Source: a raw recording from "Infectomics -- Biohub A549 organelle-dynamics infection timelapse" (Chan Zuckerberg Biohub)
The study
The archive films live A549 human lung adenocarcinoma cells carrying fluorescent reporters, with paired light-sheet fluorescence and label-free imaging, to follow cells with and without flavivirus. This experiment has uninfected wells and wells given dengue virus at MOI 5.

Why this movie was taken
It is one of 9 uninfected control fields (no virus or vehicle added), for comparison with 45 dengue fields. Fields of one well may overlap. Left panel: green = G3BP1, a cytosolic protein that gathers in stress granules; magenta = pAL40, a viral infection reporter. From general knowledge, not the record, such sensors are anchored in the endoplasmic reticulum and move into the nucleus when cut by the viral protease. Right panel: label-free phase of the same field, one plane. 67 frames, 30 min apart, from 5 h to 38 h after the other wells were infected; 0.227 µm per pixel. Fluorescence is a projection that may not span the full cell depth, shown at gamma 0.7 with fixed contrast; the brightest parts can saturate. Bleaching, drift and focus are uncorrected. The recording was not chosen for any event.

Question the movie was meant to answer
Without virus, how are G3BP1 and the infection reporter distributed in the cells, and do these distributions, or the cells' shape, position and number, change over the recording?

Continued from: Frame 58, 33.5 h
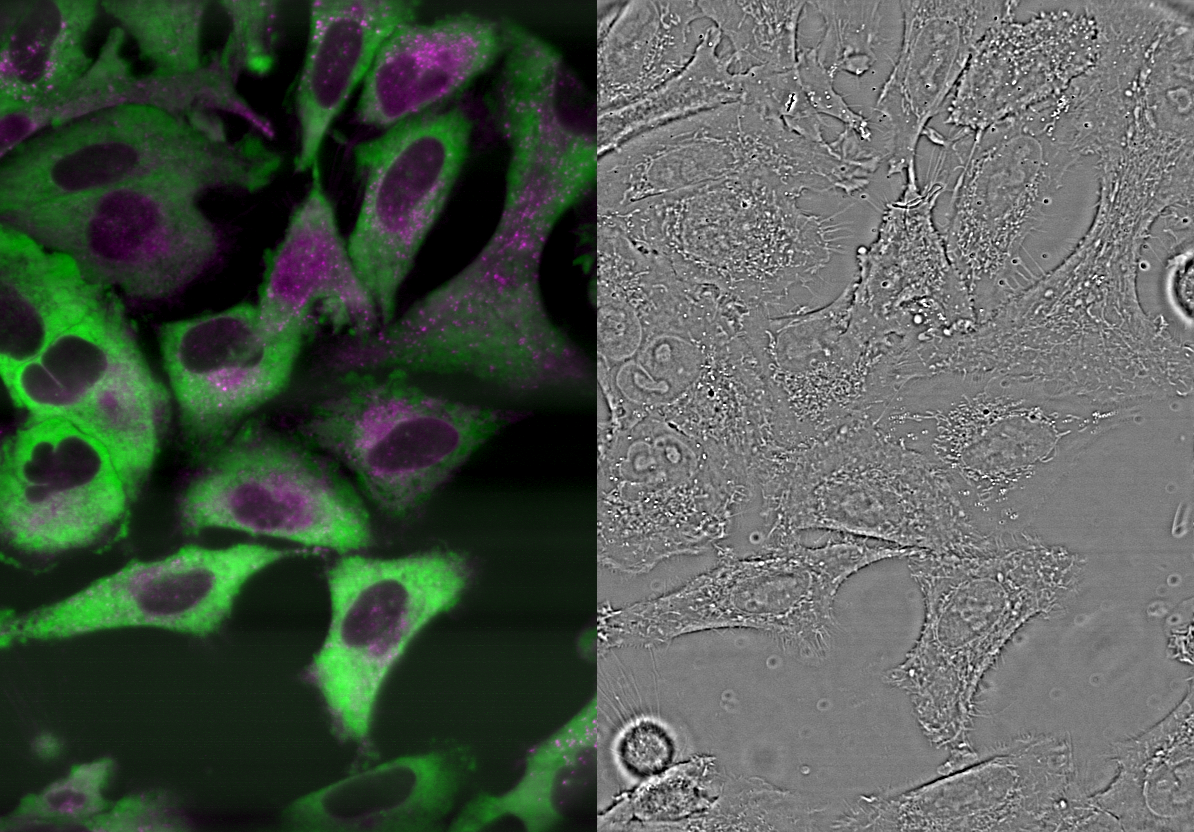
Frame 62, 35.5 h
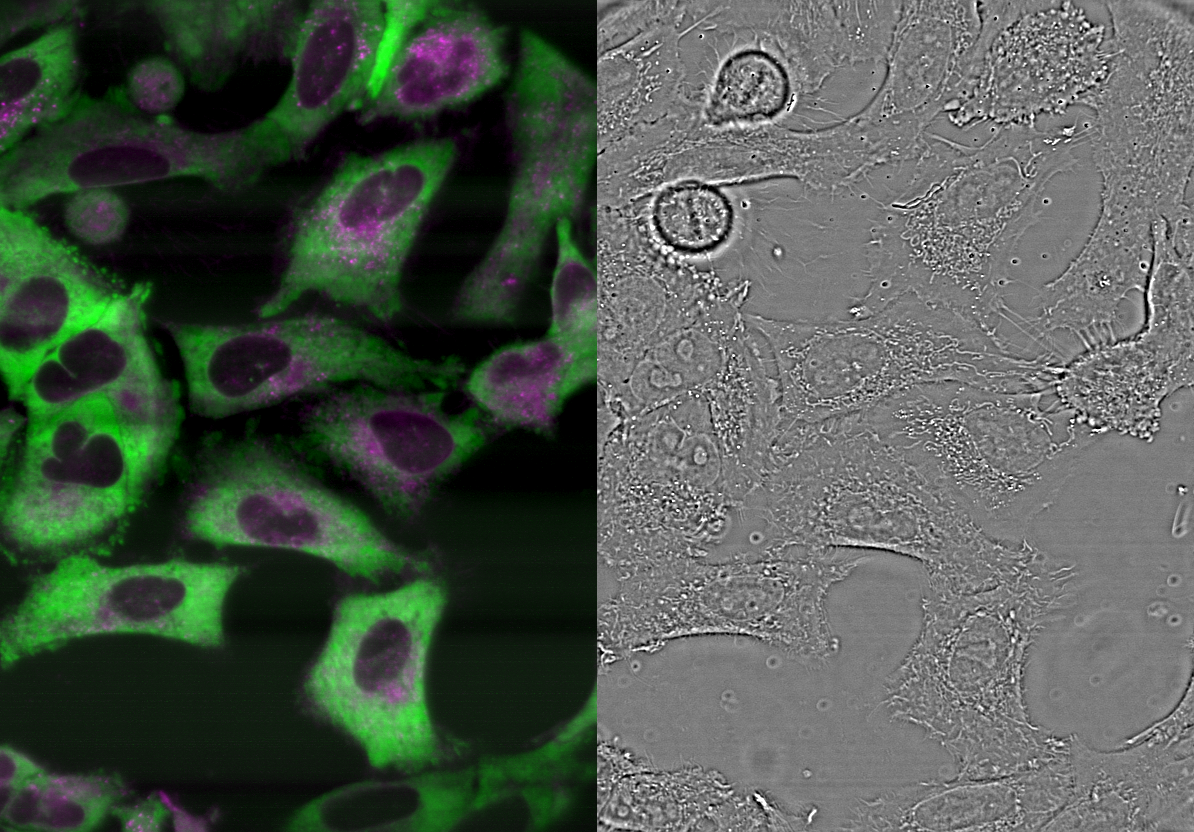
A broad upper-island cell enters mitosis, probably reaching metaphase by 35.5 h. It is still flat with a distinct nucleus at 34.5 h, but rounds by 35.0 h amid retraction fibres, and a central bar at 35.5 h probably marks aligned chromosomes; pAL40 forms curved layers around the centre, as ER cleared from the spindle would. A second cell rounds above it by 35.5 h and also shows a faint central band, so mitosis is likely. Both look dim, perhaps because their tops rise beyond the projection. The lower-group round body re-spreads by 34.0 h beside its neighbour, as expected of a daughter, and the rounded right-edge cell has flattened too.

The pAL40-rich crawler loses its tether after 34.0 h, squeezes across the island and contracts at a right-edge neighbour by 35.5 h. The central cell elongates behind it. The left bright cell builds a curved ruffle at 34.0 h and withdraws it by 35.0 h, while its partner spreads downward.

The crawler carries marked pAL40 over its nucleus, but only about 1.2 times the surrounding cytoplasm at 34.0 h and within a visible rim, fitting overlap in a thick cell. G3BP1 forms no convincing granules.

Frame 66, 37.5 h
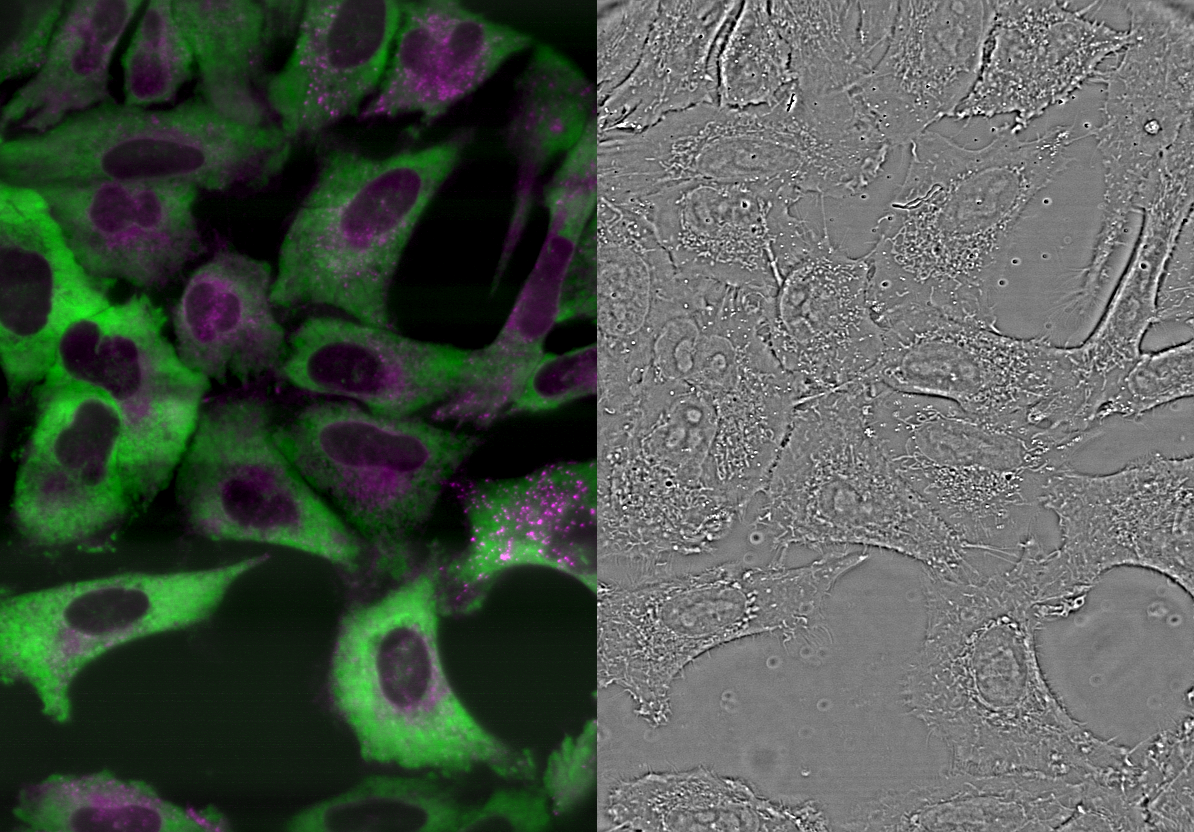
Both rounded upper-island cells divide, confirming that both were in mitosis. The lower cell, probably in metaphase at 35.5 h, has two spreading daughters by 36.0 h; the upper one stays round until then, becomes two rounded bodies by 36.5 h and re-flattens with distinct nuclei by 37.0 h. The lower pair's nuclei are lobed, one with three apparent lobes at 36.5 h that look more compact by 37.5 h, perhaps as a newly formed nucleus expands or rotates. pAL40 draws a thin ring around each lobe by 36.0–36.5 h and is brightest in the clefts between them. This fits an ER-linked reporter in re-forming nuclear envelopes, with overlap in thick cells adding signal over the nuclei, and does not require release.

The bright island pair pushes a ruffled margin into the gap beside the central cell. A puncta-rich cell enters from the right, is blebby at 36.5 h, then spreads to meet the lower bright cell by 37.5 h. The pAL40-rich crawler stretches into a thin spindle, its nucleus rimmed by pAL40 with similar haze inside and out. G3BP1 remains free of convincing granules.

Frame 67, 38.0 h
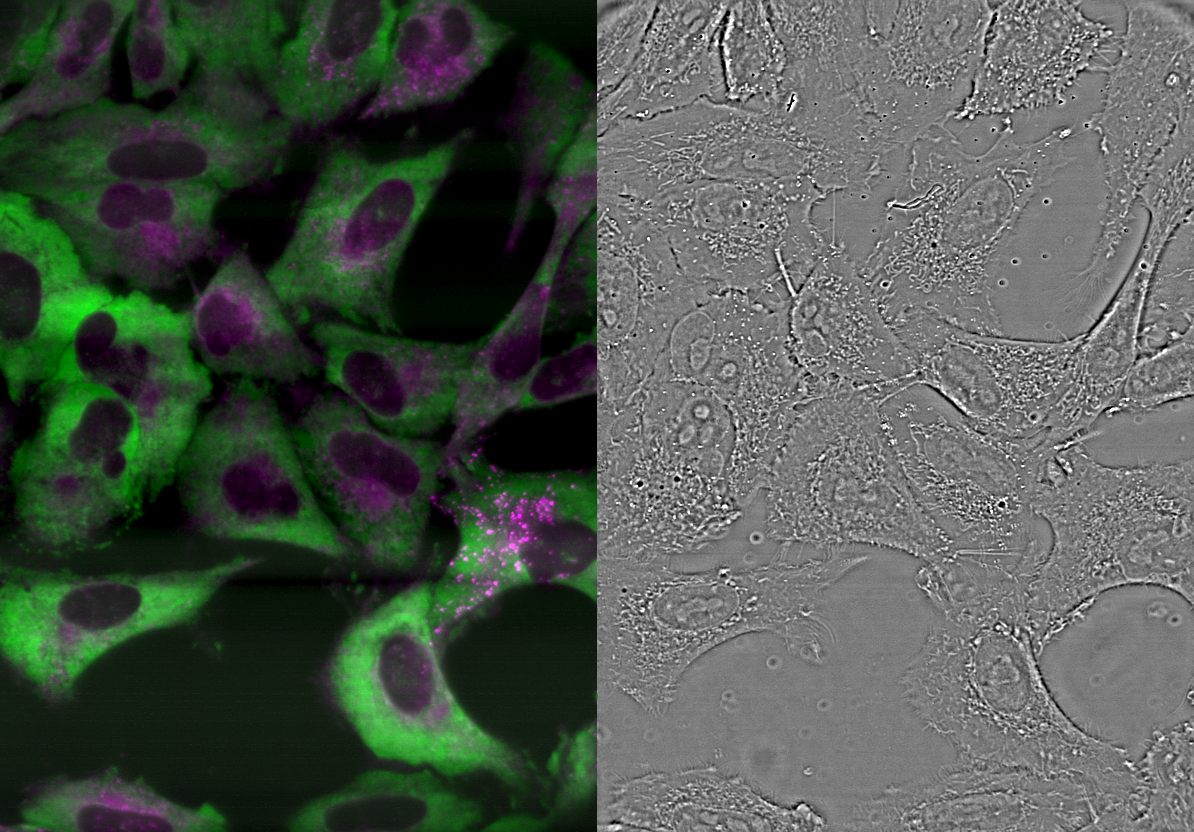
The newly divided upper-island cells continue spreading and sort their organelles away from their nuclei. The lower pair's central daughter changes from rounded to triangular, its nucleus shifts to one side, and the pAL40 that lay across it gathers beside it. In its probable sister, pAL40 likewise moves from the nuclear cleft to one side. This favours overlap in thick, re-spreading cells over reporter trapped inside nuclei.

The pAL40-rich crawler drives its nucleus toward its lower contacts; the nucleus widens as its rear thins to a tether, suggesting release from a tight squeeze. The puncta-rich cell advances from the right, its puncta massed ahead of a now-visible darker nucleus. In the lower bright island cell, a small nuclear lobe looks almost separate, through rotation or true separation.

The recording thus ends with movement, division and lobed nuclei, but no convincing G3BP1 granules or sustained pAL40 nuclear filling. Cells crossing the field edge prevent a simple proliferation count.

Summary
Without virus, these A549 cells build a restless, partly cohesive epithelium: they spread, crawl, meet, pull apart and divide while the cytoplasmic reporters follow their changing shapes. At 5 h many cells were blebbed and separated by large gaps. By 15 h most had flattened and lost their blebs, and the island closed most of its upper gaps by 23 h. Cells repeatedly built and dropped ruffled fronts, often changing direction on contact, as in contact inhibition of locomotion. One bright cell at the island's lower margin collapsed at 24.5 h and re-spread by 28 h, a reversible loss of adhesion.

Cells divided at about 5.5–6.5 h, 9–10 h, 16.5–17.5 h, 18–19 h, probably 33–34 h, and twice at 35–37 h. In the divisions where the nucleus could be followed, G3BP1 entered the former nuclear region, then was excluded as nuclei re-formed, consistent with envelope breakdown and reassembly. Several cells kept lobed nuclei, and lobing followed some divisions.

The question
The movie largely answers it for this field. G3BP1 stays diffuse and cytoplasmic, excluded from interphase nuclei, without convincing granules, and varies between cells. pAL40 outlines nuclei as a thin rim, fills a perinuclear haze and marks puncta, as expected of an intact reporter in the ER and nuclear envelope. Its nuclear level stays close to the surrounding cytoplasm (median ratio about 0.8–1.4 over time, few nuclei per time, single cells up to about 2.4). In one dengue field of the same experiment that ratio passed ten by 17 h and bright G3BP1 granules appeared, so both readouts can respond and did not here. Nuclear-region signal rises transiently in some cells (23, 34 and 36.5 h), best explained by overlap, though the projection cannot always separate the two. Shape and position change continually. Cells cover somewhat under 60% of the field at 5 h and about 80% at 38 h, through division, spreading and entry, but cells crossing its edges, and a whole-field shift of about 14 µm at 25–25.5 h, prevent a proliferation estimate. One field cannot represent all controls.

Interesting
1. Lobed nuclei recur through division: a lobed or double-nucleated mother gave two multilobed daughters (16–19 h), island daughters stayed lobed afterwards, and another pair formed lobed nuclei at 36 h. Chromosome missegregation is possible; I am confident of lobing, not cause. Live histone and lamin markers with volumetric imaging would test it.

2. pAL40 often gathers in nuclear clefts (24.5, 28 and 36.5 h), shifts as cells repolarize, and rings each new nuclear lobe after mitosis. The rims point to ER and nuclear envelope; the clefts may hold ER, Golgi or lysosomes around the centrosome. High confidence in the rims, low in the identity of clefts and puncta. Organelle and centrosome markers, plus microtubule depolymerization, would tell.

3. Puncta per cell area fell by about a third between 5 and 20 h and then levelled off, while a few cells stayed puncta-rich. Another field of this well showed a similar fall, but a third ended where it began. Cells may clear aggregates, dilute them by division or differ in expression. Confidence is low, because bleaching, focus and cell turnover could contribute. Single-cell tracking with bleaching controls, lysosomal markers and degradation inhibitors would separate these.

